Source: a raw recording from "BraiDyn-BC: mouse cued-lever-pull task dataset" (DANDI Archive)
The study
Water-restricted, head-fixed mice learn over 15 sessions to pull a lever with the right forelimb after a tone for water, while the dorsal cortex is imaged. The collection was made to relate cortex-wide activity to movement and to behavioural change during learning; rest and sensory stimulation were also recorded.

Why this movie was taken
It is an awake resting session after training day 1, with the animal satiated, no tones or rewards, and the lever free to pull. Male VGluT1-Cre::Ai162 mouse, 197 days old. GCaMP6s in excitatory neurons is imaged through the intact skull and reports population calcium, not single cells. Olfactory bulbs top, visual cortex bottom, left hemisphere left. Left panel: blue-excited fluorescence, fixed contrast. Right panel: blue minus violet dF/F against each pixel's 25th percentile in this clip, -6.0% (black) to +27.3% (white); brighter is more active, and some blood-flow signal remains on vessels. Excerpt of 0-59.4 s, 199 frames about 0.3 s apart, each averaging 9 raw frames, so fast events are blurred. Motion-corrected by the authors; no bleaching correction. Spatial scale not recorded. Lever pulls: 23.1, 23.8, 26.4, 33.2-33.6, 34.9, 35.9-36.1, 39.1, 40.7, 42.2-43.9, 45.7 s; no licks. Not selected for content; may be uneventful.

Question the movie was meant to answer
How does activity across the dorsal cortex vary at rest, and does it relate to spontaneous lever pulls or body movement?

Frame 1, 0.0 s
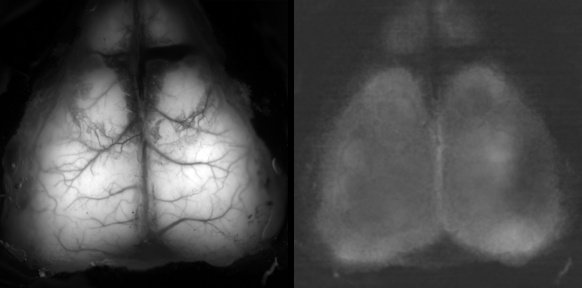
The dorsal cortex of an awake, head-fixed mouse lies under its intact skull, with the olfactory bulbs in front, then frontal motor areas, somatosensory cortex laterally, midline retrosplenial cortex, and visual cortex at the back. Excitatory neurons here carry GCaMP6s, which brightens when spikes and synaptic input raise calcium. Each point sums many cell bodies and much neuropil, and the slow indicator smears brief bursts over a second or so. In other awake mice, thalamic input, long-range and callosal connections, and arousal-linked neuromodulators shape resting activity into patterns that are often bilateral, and movement recruits much of the cortex. With the animal sated and no tones or rewards, the recording can ask which fluctuations arise internally and which accompany self-initiated pulls.

The cortex starts in a modestly active, uneven state, well before the first logged pull at 23.1 s. Most of it sits only slightly above its own low baseline, while posterior, probably visual, cortex is more active on both sides, more strongly on the right. A patch of right somatosensory cortex, probably its limb territory, is also raised, about twice as much as the matching site on the left. Body movement could contribute, but it is not visible. The bright midline strip follows the sagittal sinus, so it probably includes residual blood signal.

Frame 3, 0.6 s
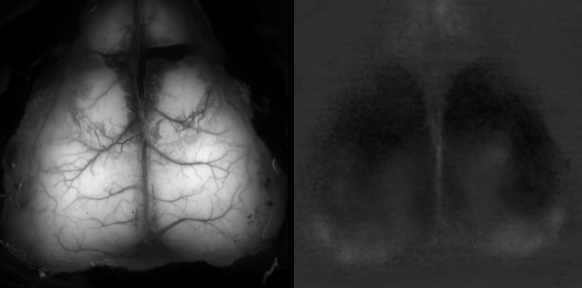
Excitatory activity falls together across both hemispheres within about 0.6 s. The drop is not uniform. Right frontal cortex is already low by 0.3 s, while the right, probably limb somatosensory, patch and posterior visual cortex are still raised. By 0.6 s frontal and lateral territories on both sides are below their own 25th-percentile level, the limb patch has nearly gone, and only the posterior rim stays slightly elevated. The olfactory bulbs fade too.

A loss of shared drive would do this: as spiking and synaptic input drop, calcium is pumped out and GCaMP6s releases it. Because the sensor itself decays slowly, the neurons probably quietened somewhat before the signal bottomed out. The cause may be a quiet phase of a slow resting fluctuation, or the end of an unseen movement; no lever pull is near. Imperfect blood-signal subtraction could deepen the dip, and the sinus strip persisting as cortex darkens supports its partly vascular origin.

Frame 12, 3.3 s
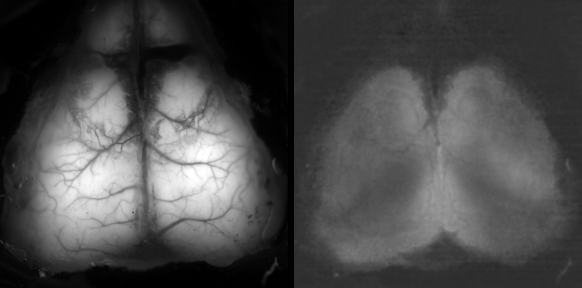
Excitatory activity recovers in sequence, roughly from front to back and nearly in mirror image across the hemispheres. Frontal motor cortex rises first, by 1.2 s, while somatosensory cortex is at its lowest. Meanwhile the trough moves back: visual cortex, still raised at 0.6 s, is deepest near 1.8 s. A first, weak spread reaches most of the cortex at 2.1 s but recedes from limb somatosensory and visual areas, leaving frontal cortex and paired lateral patches, probably somatosensory, by 2.4 s. Retrosplenial cortex then climbs steeply between 2.7 and 3.0 s, and by 3.3 s most areas are active, with central parietal territory lagging.

Both the dip and the rebound therefore travel. Long-range corticocortical links, or thalamic input reaching areas at different times, could do this, with callosal axons coupling the hemispheres. Slow travelling waves are a hallmark of sleep and anesthesia but also occur in resting wakefulness [PMC5401891], so they do not by themselves imply drowsiness. No pull is near, though unseen movement remains possible. The fronts cut across vessels, which favours neural activity over blood flow.

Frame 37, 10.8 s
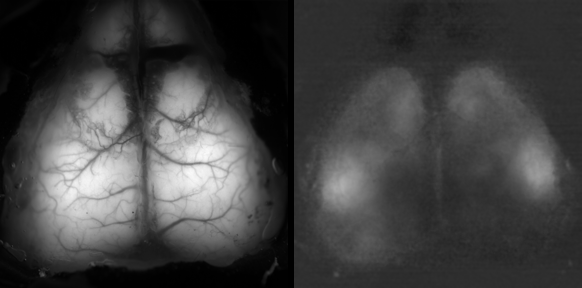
Excitatory activity keeps swinging between widespread activation and quieter spells, without a fixed order of recruitment. It is strongest at 3.6-3.9 s, when a right, probably limb somatosensory, focus (about 15%, against 10% on the left) and both visual areas lead. Paired lateral patches dominate by 4.5 s, and most cortex falls to within 1-3% of baseline by 5.7 s.

The next rise begins on the midline: retrosplenial and medial frontal cortex are the most active areas at 6.0 s, and frontolateral bands peak only at 6.9 s. The earlier front-first order is therefore not obligatory. By 8.4 s the bands have faded while retrosplenial, medial frontal and visual cortex are active; another low follows at 9.6 s. Lows about 4 s apart are too few to show a rhythm. No pull is near, so internal drive, perhaps arousal or thalamocortical loops, is likely, though whisking or facial movement could also contribute.

The newest rise is more selective. At 10.8 s both lateral patches, probably whisker or face somatosensory cortex, are strongly active with weaker frontal foci, while retrosplenial cortex stays low. Linked sensory and motor areas can therefore activate without the midline network, and whisker movement is a plausible but unseen trigger.

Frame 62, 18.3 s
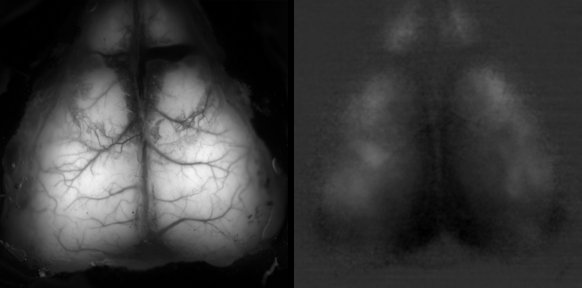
Excitatory activity keeps moving between cortical networks instead of rising and falling as one. As the lateral patches fade, visual cortex is active on both sides at 11.7-12.0 s, more on the right. By 12.3-12.6 s activity has moved to frontal, lateral somatosensory and retrosplenial cortex, and visual cortex drops below baseline by 13.2 s. A modest, nearly even rise covers the cortex at 14.7-15.0 s.

Anterolateral frontal cortex leads at 15.9 s. By 17.1 s frontal, lateral somatosensory and retrosplenial cortex are strongly active together, while visual cortex and paired parietal islands stay low. Within 0.6 s frontal cortex has fallen and the signal sits in lateral and limb somatosensory and visual cortex; by 18.3 s the midline network has collapsed, leaving weaker frontolateral activity. Front-first recruitment does recur here, so frontal corticocortical output or shared arousal may start some episodes.

Bilateral matching also breaks: a focus in left, probably limb somatosensory cortex exceeds its right partner through much of 11.7-15.0 s and again at 17.4-18.3 s. Right-limb movement is plausible, but no pull is logged. The olfactory bulbs, previously low, rise from 17.4 s and are active at 18.3 s, perhaps from sniffing.

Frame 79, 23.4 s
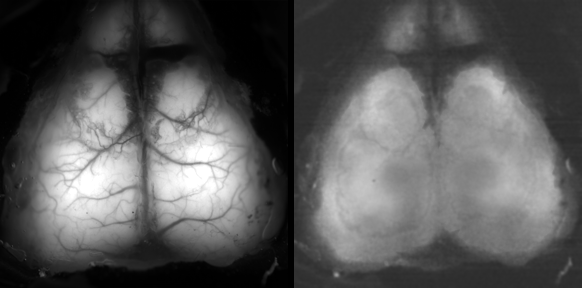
Excitatory neurons across the dorsal cortex are recruited from front to back around the session's first logged pull, at 23.1 s. Until then the networks had kept alternating: frontolateral cortex fell silent by 19.2 s, lateral somatosensory patches with weaker midline activity followed at 20.1 s, and a bilateral frontolateral band, possibly face or mouth sensorimotor cortex, peaked near 21.6 s.

That band is fading at 22.5 s but brightens again at 22.8 s, just before the pull, while the rest of the cortex is still at or below baseline. At 23.1 s frontal motor and lateral somatosensory cortex jump to about 12-16% with visual cortex and the parietal islands still low. By 23.4 s limb somatosensory and visual cortex have joined, and both hemispheres are strongly raised.

The frontolateral rise could be preparatory, or an earlier band returning by chance. A right-forelimb command alone should favour left motor and somatosensory cortex. Left frontal cortex is only modestly stronger, so posture change, whisking and arousal-linked cholinergic or noradrenergic drive probably spread the activation. Raw GCaMP6s fluorescence brightens almost as much within 0.3 s, with no matching brain shift, so the burst is mainly neural.

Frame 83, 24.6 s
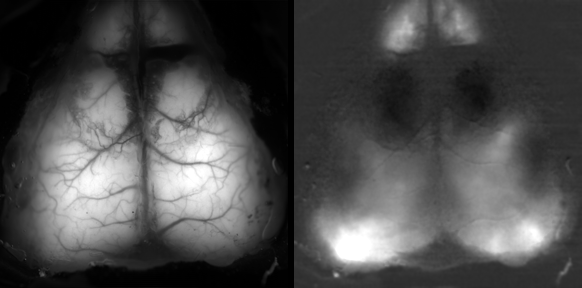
Excitatory activity sweeps out of frontal cortex into visual cortex within about 1.2 s, so the near-global activation at 23.4 s was one moment of a travelling episode. Frontal motor areas are already falling by 23.7 s, while the lagging parietal islands fill in. Parietal and medial somatosensory cortex are strongly active by 24.0 s, as the lateral margins drop out, and then fade. Visual cortex keeps climbing on both sides, more on the left, reversing its earlier right bias.

Frontal cortex shows no new rise with the second pull at 23.8 s and sinks below baseline by 24.3 s. Pull-related output may therefore be brief or hidden by the ending episode. A real drop in firing is likely, but a delayed blood-volume increase, incompletely subtracted, could deepen it; vessels stand out as the cortex darkens.

The visual surge could reflect corticocortical propagation, arousal, or eye movement. The olfactory bulbs also brighten, consistent with sniffing, so arousal may outlast the motor phase.

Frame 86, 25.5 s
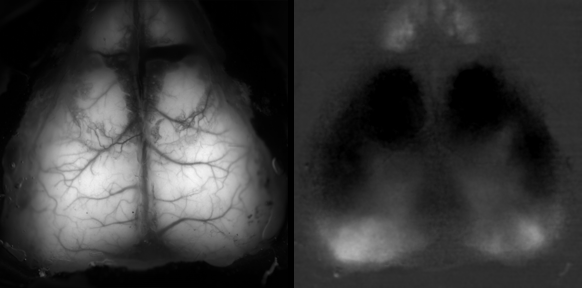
The posterior phase of the episode ends, and excitatory activity falls across the dorsal cortex, deepest in front. Visual cortex holds its high level until 24.9 s, then fades quickly on both sides by 25.5 s while staying above its baseline. GCaMP6s decays slowly, so firing there probably fell off sharply around 24.9 s, with the remaining signal partly calcium clearance.

Frontal motor cortex, already low, pauses near 24.9 s and then drops to the display floor, joined by the lateral somatosensory margins on both sides. This spread suggests withdrawal of shared drive, perhaps with inhibition after the burst, rather than a front simply moving back. A delayed blood-volume rise could deepen the trough, although vessel outlines weaken as it forms.

The olfactory bulbs dim as visual cortex does, so any lingering arousal or sniffing is probably waning. Frontal cortex shows no build-up 0.9 s before the 26.4 s pull.

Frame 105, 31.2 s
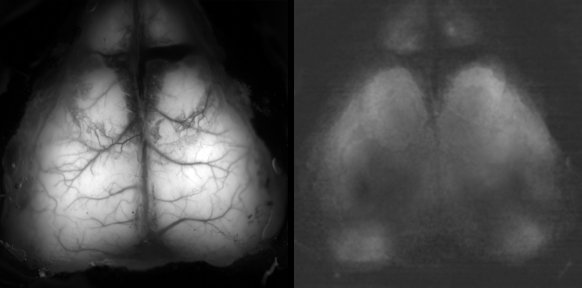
Excitatory activity rises briefly across the cortex around the 26.4 s pull, hands back to visual cortex, then starts a new front-first episode. Frontal and lateral cortex are at or near their floor at 26.1 s and partly recovered at 26.4 s. By 26.7 s every area has risen: limb somatosensory cortex and the parietal islands reach 8-9% and visual cortex 12-15%, while frontal cortex climbs from -6 to only about 2%. The pull therefore does come with a joint rise, but a small, posterior-weighted one from a low start, unlike the frontal-lateral burst near 23.1 s.

By 27.3 s frontal cortex has sunk again while visual cortex stays high on both sides, so its decline at 25.5 s was a pause rather than the end of the posterior phase. A small left focus, probably in limb somatosensory cortex, could reflect right-forelimb feedback, but a similar focus appeared earlier without a pull. Visual cortex is back at baseline by 28.8 s, then revives weakly together with the paired parietal islands at 29.4 s.

At 30.3 s posterior cortex is low while frontal cortex begins to rise; by 31.2 s frontolateral cortex is active bilaterally, more on the right, with weak visual activity. With the next pull 2 s away, shared arousal or unseen movement is likelier than a forelimb command.

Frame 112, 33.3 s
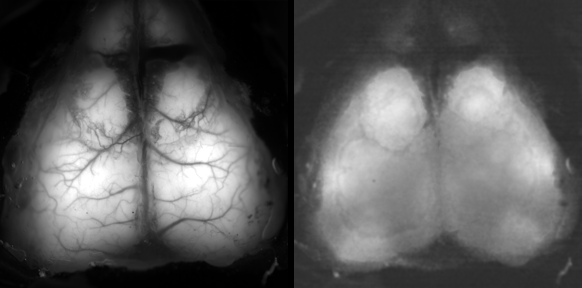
Frontal motor and lateral somatosensory cortex switch on abruptly in both hemispheres as the 33.2 s pull begins, after the previous front-first episode has passed to posterior areas. Frontolateral activity grows until 32.1 s while visual cortex goes quiet. Retrosplenial cortex then brightens in matching strips from 32.4 s, and visual cortex rises again by 32.7 s.

A right, probably limb somatosensory, focus grows to 33.0 s with a weaker left partner. This side mainly represents the left limbs, so a postural shift is plausible but unseen.

At 33.0 s frontolateral cortex is still falling; one frame later frontal cortex on both sides has more than doubled, from about 9 to 22%, and is the most active territory. The slightly larger left focus fits a right-forelimb command, but the near-equal right side and paired lateral patches suggest added whisker or face movement and arousal. Unlike at 23.1 s, no frontolateral rise comes just before this pull, although frame averaging hides whether the burst leads or follows movement. Pull-to-pull recruitment therefore varies: frontal cortex dominates here but barely passed baseline after the 26.4 s pull.

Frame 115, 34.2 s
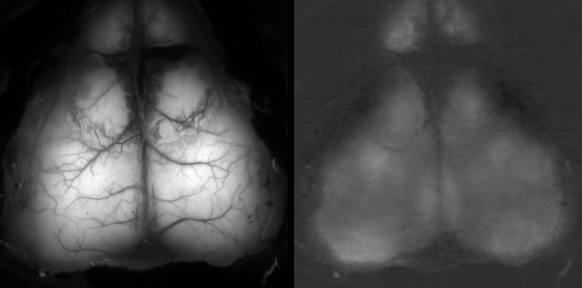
Excitatory activity leaves frontal motor cortex as the pull ends at 33.6 s, and passes to limb somatosensory and visual cortex, much as it did after 23.1 s. Frontal cortex falls from about 22% to 14% by 33.6 s and 7% by 33.9 s, while paired foci, probably forelimb or hindlimb somatosensory cortex, stand out most clearly and visual cortex stays raised, more on the left. By 34.2 s both are fading.

Sensory feedback from the moving limb could prolong the foci, and the slightly stronger left one fits the right forelimb; its right partner suggests bilateral posture or callosal coupling. The frontal fall is steep, but raw fluorescence falls with it and no brain shift accompanies it, so firing probably dropped sharply.

The olfactory bulbs brighten as cortex quiets, consistent with sniffing. At 34.2 s, faint retrosplenial strips and medial frontal foci emerge while the frontolateral margins drop below baseline; whether these precede the 34.9 s pull is unclear.

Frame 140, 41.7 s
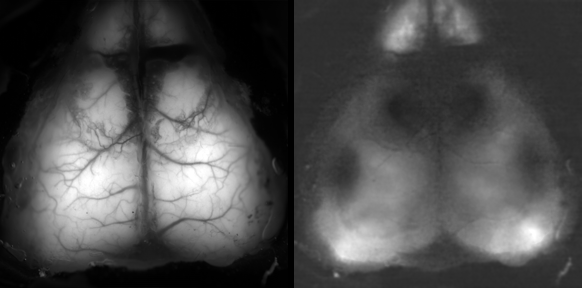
Excitatory activity settles into a posterior state during this cluster of pulls, with visual and medial somatosensory-parietal cortex active while frontal motor cortex is mostly suppressed. Most pulls also carry a modest joint rise: with the 34.9 s pull frontolateral cortex climbs from about -1 to 7% by 35.1 s and other areas brighten too, before activity moves to limb somatosensory and visual cortex by 35.4 s. After the 35.9-36.1 s pull, visual cortex reaches the display ceiling by 36.6 s with medial frontal cortex below baseline. Frontal and lateral cortex then sink close to the floor at 37.8 s, while visual cortex wanes more slowly.

The paired parietal islands grow from 38.1 s and are the strongest areas at 39.3 s, just after the 39.1 s pull. At 40.5 s weak frontolateral foci and a left limb focus appear; after the 40.7 s pull limb, parietal and visual cortex rise together, and by 41.7 s the posterior pattern is back, about equal in the two visual areas.

The load sensor gives its largest reading of the clip at 40-42 s, so limb feedback, posture and arousal probably sustain this state; the olfactory bulbs brightening at 36.6 and 41.1 s fits sniffing. Sharp vessel outlines near 36.6 s coincide with a tiny brain shift, which slightly sharpens the contrast.

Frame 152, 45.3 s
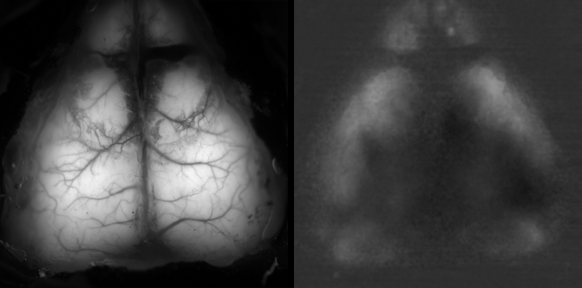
Excitatory activity breaks out of the posterior state and runs through a full front-to-back cycle during the long 42.2-43.9 s pull. At 42.3 s, just after onset, medial frontal cortex is at its floor while visual cortex stays active, so the pull again starts without a visible frontal ramp. Frontolateral cortex switches on bilaterally by 42.9 s and strengthens to 43.5 s as visual cortex wanes, which fits the hold or added face and posture movement better than preparation.

As the lever is released, activity shifts by 44.1 s to paired limb somatosensory-parietal and visual cortex. Limb feedback is plausible, but the near-equal sides suggest bilateral posture or shared arousal. The olfactory bulbs dim and brighten with this posterior phase, so sniffing or a blood signal may be shared.

By 45.3 s frontolateral cortex is active again, 0.4 s before the next pull. This could be preparatory, but similar bands arose without pulls and the previous one came only 2.4 s earlier.

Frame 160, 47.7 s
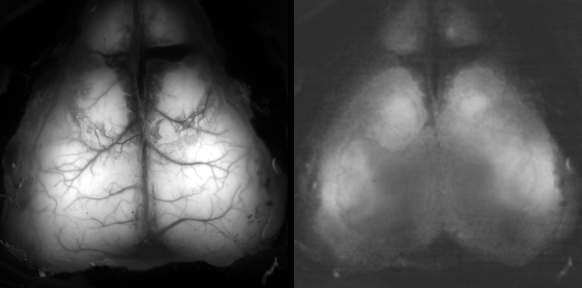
Excitatory activity completes one front-to-back cycle around the 45.7 s pull, then switches on a different sensorimotor network. Frontolateral cortex, already rising at 45.3 s, strengthens on both sides by 45.6 s and peaks at about 20% at 45.9 s, as frontal, limb and lateral somatosensory cortex join. This pull, like the first one, therefore has a visible frontolateral rise beforehand. It could be preparatory, or a recurring band that happened to coincide.

By 46.2 s activity is weaker but spread into visual cortex. At 46.5-46.8 s a right, probably limb somatosensory, focus persists with only a faint left partner, and the frontolateral margins drop to the floor by 47.1 s. Feedback from the pulling right forelimb should favour the left, so left-limb or postural movement is likelier.

By 47.4 s paired medial frontal and lateral, probably whisker, somatosensory patches are active while visual cortex is below baseline. Linked whisker sensory and motor areas would fit. At 47.7 s activation spreads widely, strongest in frontal and somatosensory cortex, without a logged pull, so such events are not pull-specific. Raw fluorescence rises equally and no brain shift accompanies it, so motion does not explain the burst; unseen face movement or arousal is plausible.

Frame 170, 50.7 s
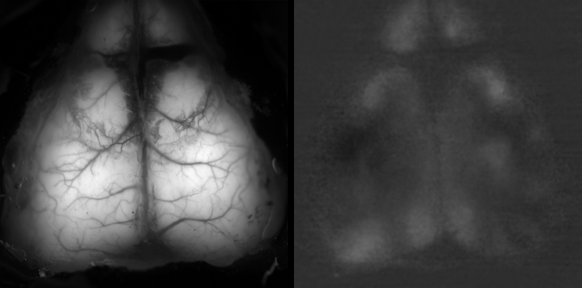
Excitatory activity collapses from the widespread burst and then passes between smaller networks, with no further pull logged. By 48.3 s the frontolateral margins have fallen from about 10% to below baseline on both sides, while a right, probably limb somatosensory, focus stands out. The margins recover by 48.6 s, and at 48.9 s a broad bilateral frontal band is active again with visual cortex below baseline. Raw fluorescence follows the initial fall and no brain shift accompanies it, so the fast swing is probably mostly neural.

By 49.5-49.8 s frontal, retrosplenial and lateral somatosensory cortex are moderately active, while paired limb-parietal territories are suppressed. The balance changes within 0.3 s: those territories refill and the right focus returns at 50.1 s. Such switching could reflect thalamic drive shifting between networks, or alternating whisker and limb movement; the right-sided bias again fits left-limb or postural input rather than the pulling limb.

Visual cortex then becomes one-sided, reaching about 10% on the left against 3% on the right at 50.4 s. At 50.7 s most cortex is quiet, leaving small frontolateral foci, stronger on the right, a left posterolateral visual patch and paired posterior midline foci. The olfactory bulbs stay modestly raised throughout. Local activity therefore persists without a cortex-wide episode or pull.

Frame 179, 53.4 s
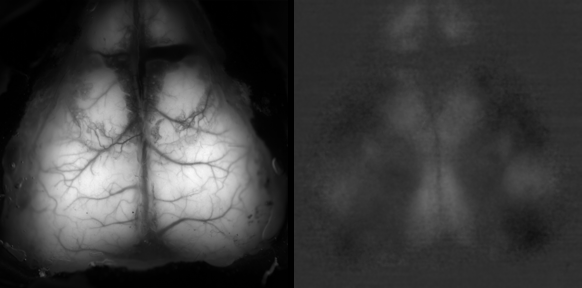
Excitatory activity passes from a frontolateral network to a midline one, with no pull logged since 45.7 s. The small frontolateral foci at 50.7 s were the start of a larger event: by 51.0 s they are strong bilateral bands, held at 51.6 s while visual cortex sinks below baseline, deeper on the right. Mouth or face movement could drive them, but recurrence without pulls weakens the preparatory reading of the similar band at 45.3 s.

By 52.2 s the bands have collapsed, and medial frontal foci, retrosplenial strips and lateral, probably whisker, somatosensory patches are active while limb-parietal territories stay low. Activity spreads weakly almost everywhere by 52.8 s, then the midline pattern returns at 53.4 s, with the right lateral patch still raised and the frontolateral margins low.

Medial frontal and retrosplenial cortex are directly connected in other mice, so reciprocal or shared thalamic drive probably co-activates them. The lateral patches suggest whisking may contribute, but here they accompany midline activity, unlike at 10.8 s.

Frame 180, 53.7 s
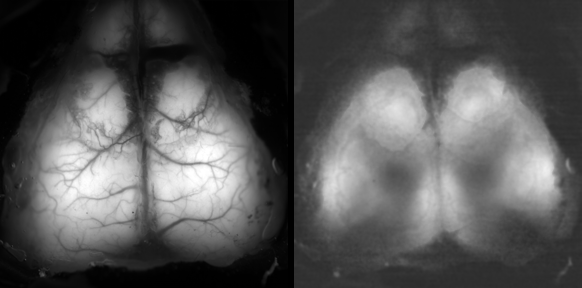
Excitatory neurons in frontal motor, lateral somatosensory and retrosplenial cortex fire up together in both hemispheres within about 0.3 s, with no lever pull logged. The nodes that were weakly active at 53.4 s, the medial frontal foci, retrosplenial strips and lateral patches, are now among the strongest, so an already selected network has been amplified. The frontolateral margins, low a moment ago, join it. Paired limb-parietal islands and visual cortex rise much less, and the olfactory bulbs do not brighten.

This closely matches the 17.1 s pattern, also without a pull, and resembles the burst at the 33.2 s pull, so the combination is not specific to lever pulling. A sudden shared thalamic or arousal drive, perhaps with whisker or face movement, would explain it; the load sensor, averaged over 2 s, shows no unusual body movement. The weaker islands argue against mainly limb feedback. GCaMP6s can rise this fast when many neurons fire together. Raw frontal fluorescence climbs by almost as much, from about 2 to 20%, with no matching brain shift, so motion does not explain the jump and it is mainly neural.

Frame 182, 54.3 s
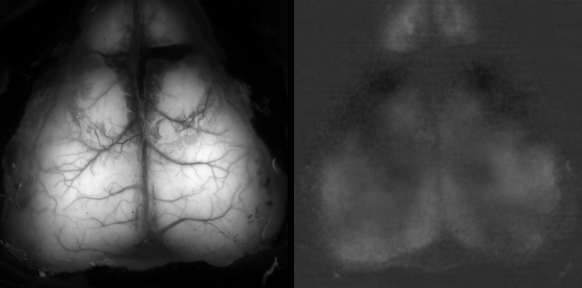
The burst ends almost as abruptly as it began, as excitatory activity drains from frontal cortex while posterior cortex responds briefly. By 54.0 s frontal motor cortex has halved, from about 21 to 11%, and retrosplenial cortex has begun to fall, but visual cortex has risen on both sides and the right lateral somatosensory patch stays relatively strong. By 54.3 s only weak traces remain in lateral, retrosplenial and visual cortex, while the frontolateral margins fall below baseline.

This abbreviated front-to-back handover resembles those after the 23.1 and 33.2 s pulls, so it does not require a pull. Unlike then, the paired limb-parietal islands rise only slightly, which fits little limb feedback here.

The olfactory bulbs brighten as frontal cortex falls, together with the visual rise, and stay raised; a sniff is plausible. Raw fluorescence falls in step. Other GCaMP6s mice lose half their signal in roughly 0.4-0.5 s on average, with wide spread [PMC4177405], so a fall this steep suggests that firing stopped abruptly rather than tailing off.

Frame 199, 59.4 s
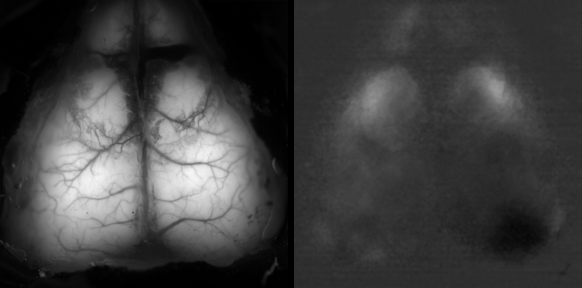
Excitatory activity rebuilds from a frontolateral trough into repeated bilateral frontal-somatosensory events, again without a lever pull. The frontolateral margins hit the display floor at 55.2 s while weak visual patches persist. Small frontolateral foci return by 56.1 s and flare briefly at 56.4 s. A stronger event at 57.3 s takes frontal and frontolateral cortex to about 10-14%, with lateral somatosensory cortex weaker. After a partial lull, it returns more durably at 58.2-58.8 s, while the limb-parietal islands and visual cortex stay low. Unlike at 53.7 s, retrosplenial cortex barely joins, so this network does not need the midline. Face or whisker movement with arousal may drive it, although the load sensor shows little body movement. By 59.4 s it contracts to frontolateral bands.

Visual cortex decouples between hemispheres: a right patch is raised at 57.0 s while the left is low, then right visual cortex is well below baseline at 59.4 s while the left is not. Local visual drive followed by inhibition could explain this, or a delayed blood-volume rise.

Across this clip, similar cortical episodes occur with and without pulls, so pulling alone does not explain them.

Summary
Excitatory neurons across the dorsal cortex stay active in this resting mouse through a few recurring networks, mostly mirrored across the hemispheres and probably coupled by callosal axons, thalamic drive and arousal. Activity dips by 0.6 s and rebuilds from frontal cortex backward by 3.3 s. Until 22 s, frontolateral, lateral somatosensory, retrosplenial and visual areas alternate, with strong joint activation at 17.1 s and no pull. Around the first pull, a frontolateral rise at 22.8 s becomes a frontal-lateral burst at 23.1 s, nearly the whole cortex is raised by 23.4 s, and activity passes to visual cortex by 24.6 s. A frontal-lateral burst accompanies the 33.2 s pull and hands over similarly. During the other pulls, cortex is often posterior-dominated, with visual cortex at the display ceiling at 24.6 and 36.6 s, interrupted by frontal episodes near 43 and 45.9 s. After the last pull, large events recur at 47.7, 53.7, 57.3 and 58.5 s, ending as frontolateral bands at 59.4 s. The fastest changes appear equally in raw fluorescence without matching brain shifts, so they are mainly neural; slow GCaMP6s and 0.3 s frames still limit their timing.

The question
The movie answers this in part. Resting activity clearly varies: it switches between networks and often, not always, runs front to back. Pulls do have a cortical correlate: most are accompanied by a joint rise, averaging about 5% across the cortex from the frame before to the frame after onset, more than at nearly all shifted times. It is large near 23.1, 33.2 and 45.7 s, small near 26.4, 34.9, 39.1 and 40.7 s, and absent when the long pull begins at 42.2 s. Frontolateral cortex rises beforehand at 22.8 and 45.3 s only. Comparable events occur without pulls at 17.1, 47.7, 53.7 and 58.5 s, so the rise is not pull-specific. Body movement, from the load sensor in 2 s averages, goes with visual, parietal and olfactory-bulb activity (rank correlations about 0.6-0.7), not frontal activity (-0.4). Three other resting mice show the same sign for parietal cortex. Ten clustered pulls cannot separate preparation, movement and feedback, and face movement was not shown.

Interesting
1. Activity repeatedly passes from frontal to visual cortex, with a pull (23.1-24.6, 33.3-34.2 s) or without one (53.7-54.3 s). Limb somatosensory cortex follows frontal cortex by about 0.3 s; the visual lag, about 0.6 s, is weak. Some episodes start on the midline (6.0 s) or leave visual cortex out (58.5 s). This could be corticocortical propagation or staggered arousal input. Lag analysis across whole sessions with pupil and face video, then brief frontal silencing, would test it.

2. Visual cortex, usually closely matched between hemispheres, can decouple: the left is raised at 50.4-50.7 s, and a compact right patch is raised at 57.0 s but well below baseline at 59.4 s. Local inhibition or a delayed blood-volume rise could explain that drop. The asymmetry is clear, its origin uncertain. Separate violet-channel traces, eye tracking and local electrophysiology would distinguish them.

3. The olfactory bulbs, low until 17 s, then rise and fall with visual cortex and body movement (24.6, 36.6, 41.1 s) and not with frontal cortex. This suggests sniffing within an aroused, moving state. Confidence is moderate, because respiration was not measured and blood signal may contribute. Recording respiration and pupil, then blocking the nostrils, would test it.

